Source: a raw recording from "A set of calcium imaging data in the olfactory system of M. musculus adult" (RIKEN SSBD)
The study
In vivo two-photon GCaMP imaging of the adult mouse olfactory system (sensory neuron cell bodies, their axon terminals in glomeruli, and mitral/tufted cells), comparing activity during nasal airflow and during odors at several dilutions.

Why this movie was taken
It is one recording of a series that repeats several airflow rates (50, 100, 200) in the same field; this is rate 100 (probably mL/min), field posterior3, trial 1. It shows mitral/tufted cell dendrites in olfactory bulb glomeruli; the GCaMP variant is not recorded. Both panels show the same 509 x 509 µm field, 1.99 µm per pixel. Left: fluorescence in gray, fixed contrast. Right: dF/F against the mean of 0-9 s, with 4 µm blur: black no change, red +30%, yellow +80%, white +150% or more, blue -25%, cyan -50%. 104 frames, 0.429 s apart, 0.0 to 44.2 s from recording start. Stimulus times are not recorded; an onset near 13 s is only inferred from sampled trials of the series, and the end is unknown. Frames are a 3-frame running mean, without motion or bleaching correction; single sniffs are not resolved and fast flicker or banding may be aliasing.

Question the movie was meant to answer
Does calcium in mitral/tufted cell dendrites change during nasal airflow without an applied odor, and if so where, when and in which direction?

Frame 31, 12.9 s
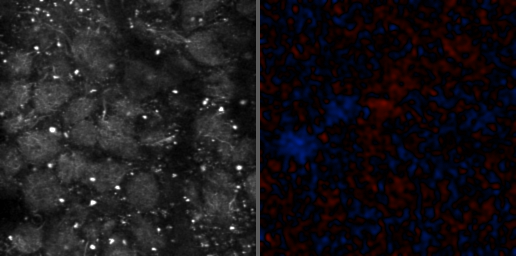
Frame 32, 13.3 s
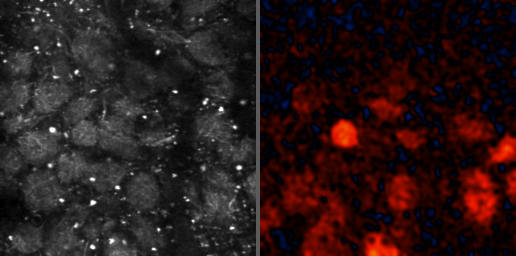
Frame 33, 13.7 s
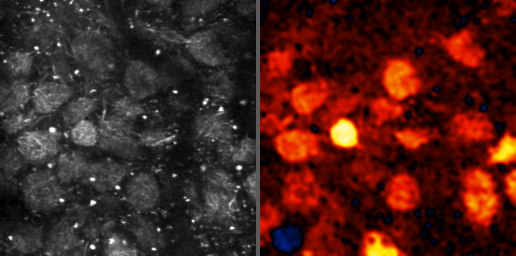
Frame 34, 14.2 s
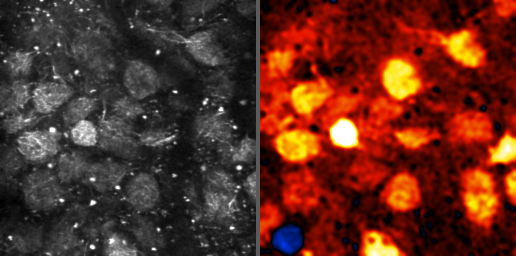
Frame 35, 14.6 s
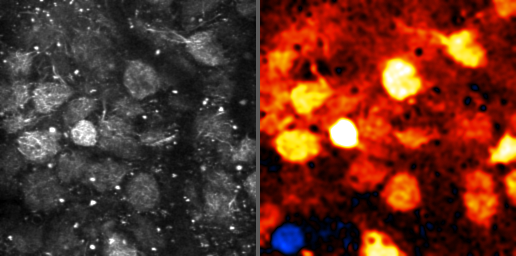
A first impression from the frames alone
One site seems to go through early excitation, the fastest undershoot, sustained low calcium and an after-airflow rebound. The notes treat the early raised tufts, the 'low area below the upper-central glomerulus' and the later 'tufts right of the small glomerulus' as separate things. In the close-ups they overlap. This site is weakly raised at 12.9 s, among the first raised at 13.3 s, and already below its mean by 15.4 s, when most responders are still high. It stays shallowly low to about 24 s and is then raised at 26.2-30.0 s, more clearly than most neighbours. A stereotyped excite-suppress-rebound sequence in one place makes neuropil dimming less likely and suggests a tuft with fast feedforward or feedback inhibition that rebounds on release. The 12.9 s rise could mean it leads the population, but frame averaging or spontaneous activity could also produce it. The identity of the site across epochs is judged by eye.

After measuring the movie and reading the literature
Airflow excites, then quiets, then re-excites one site
In a mouse's smell centre, one small patch of nerve-cell branches brightens when air starts to flow through the nose, then stays below its resting level for about eight seconds, and brightens again at about 25 seconds, perhaps because the air has stopped; it did so in all six recordings of this one field, but why is untested.

What cannot be tested comes first. There is no airflow-free movie, no record of when flow stopped and no view of sensory input, so mechanism and the words 'after airflow' are inference. The evidence concerns one site in one field.

The first reader proposed that an early rise, an undershoot and a late rise belong to one dendritic site. In six of six movies they do. A mask drawn from the late rise covers the early-rise pixels; its trace peaks near 14.2 s, stays below baseline for about eight seconds and rises again at 26-30 s. Masks redrawn from the five other movies fall on the same place, and eight of nine sub-blocks show all phases in every movie, the ninth in five of six. In the main movie alone the low masks were fragmentary, so the repeats carry that point.

The surrounding field shows a weaker version, so part of the signal is shared; the site exceeds it in both directions in six of six. Of 565 translated masks none is both as low and as strongly rebounding, although 5 and 45 match one phase.

Could processing have made it? The three-frame mean blurs about 0.4 s on each side and cannot create an eight-second low; inverting it keeps the site below baseline from frame 37. Unregistered traces agree. Scan order does matter for onset: lower rows appear earlier, and correcting for this removed one of my own counter-examples. Display scaling makes amplitudes approximate. A single optical plane could mix dendrites below about 14 µm.

Two stronger claims fail. The 12.9 s lead is absent in five of five other movies, and a lower-left region rises and undershoots earlier in six of six, even after row correction, although its 200_4 trace is anomalous. The site does precede two bright glomeruli in six of six.

Mechanism remains open. Inhibition and loss of sensory drive would look alike; published glutamate imaging favours reduced input. Post-inhibitory rebound went against the test: across the field, more suppressed places rise less, and the largest late riser was scarcely suppressed. Local evidence for it is weak (r = -0.27) or not significant (p = 0.39).

The nearest opened paper is PMC4219419, with phasic-on and occasional off-responses to odor. What is left as new is the three phases at one site under airflow without applied odor. The probable source, Iwata et al. 2017, and Wu et al. 2017 could not be read, so even that may be in print.

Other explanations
1. Field-wide common signal (neuropil, haemodynamics, focus). The non-hot field has a weaker low in 5 of 6 movies (-0.01 to -0.05; +0.02 in 200_4) and a later rise in 6 of 6 (+0.03 to +0.13), so it contributes; the site minus field is still -0.04 to -0.11 and +0.07 to +0.17 in 6 of 6. About 10% as the full explanation.
2. Adaptation or loss of sensory or breathing-linked drive, then its return: about 40%. Needs sensory-terminal or glutamate imaging; cannot be run here. PMC8059884 reports that M/T calcium suppression nearly always accompanies reduced glutamate input.
3. Different dendrites mixed in one ROI: lowered by the sub-block test (8 of 9 blocks in 6 of 6 movies) but not excluded below about 14 µm; about 20%, overlapping with 1 and 2.
4. Spontaneous fluctuation: unlikely for the sequence (time-locked in 6 of 6); favoured for the 12.9 s lead (absent in 5 of 5).
5. Glow from the upper-central glomerulus: would raise, not lower, the site at 15-20 s.
6. Averaging and scan order: see the full report; they affect onset ranking, not the sequence.

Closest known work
Nearest opened: PMC4219419 (opened by keyword): odor calcium imaging in mouse; mitral cells occasionally show off-responses, tufted cells fast phasic responses and no off-responses in almost 1,000 cell-odor pairs. Same: phasic-on and off dynamics. Differs: odor and single cells. Left as new: the three phases together at one glomerular-layer site under airflow without applied odor, 6 of 6 movies.
PMC8059884 (opened): biphasic excitatory-suppressive glutamate responses in 3.5% of glomerulus-odor pairs. Differs: odor; no off-rise in the passages read.
PMC6597857 (opened): inhalation of clean air alone can excite or suppress M/T cells. Differs: single inhalations.
PMC3027679 (opened): deodorised airflow at several rates, M/T units in rat. Differs: electrophysiology, no such sequence in the passages read.
PMC12506969 (opened) and PMC13116878 (opened): airflow affects bulb circuits or basal activity; no such sequence in the passages read.
PMC11908152 (opened): odor excitation and suppression in M/T glomeruli.
PMC6596515 (Wu et al. 2017, airflow-evoked patterns): could not be opened; may contain off-responses.

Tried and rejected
Corrected since the first draft: a lower-right glomerulus had been listed as rising before the site from raw half-rises. After adding scan-row time it is earlier in only 2 of 6 movies, by about 0.04 s, and later in 4, so that evidence is withdrawn; the lower-left region replaces it (6 of 6). The row correction assumes a top-to-bottom scan: half-rise falls by 0.66-0.79 s down the field in 6 of 6 movies and by at most 0.05 s across it, steeper than the 0.43 s that scanning alone predicts, so direction is inferred and part of the gradient is unexplained.
Rejected: 'fastest', 'leads', rebound as a field rule. Not used: local early-rebound correlation 0.63, which fell to 0.28 in split halves with early-map reliability 0.32. A check stopped with an error after seven ROIs; the remaining ones were measured in a check.
Cannot be run: no-airflow control, flow timing, sensory-terminal or glutamate imaging, pharmacology, unaveraged frames.

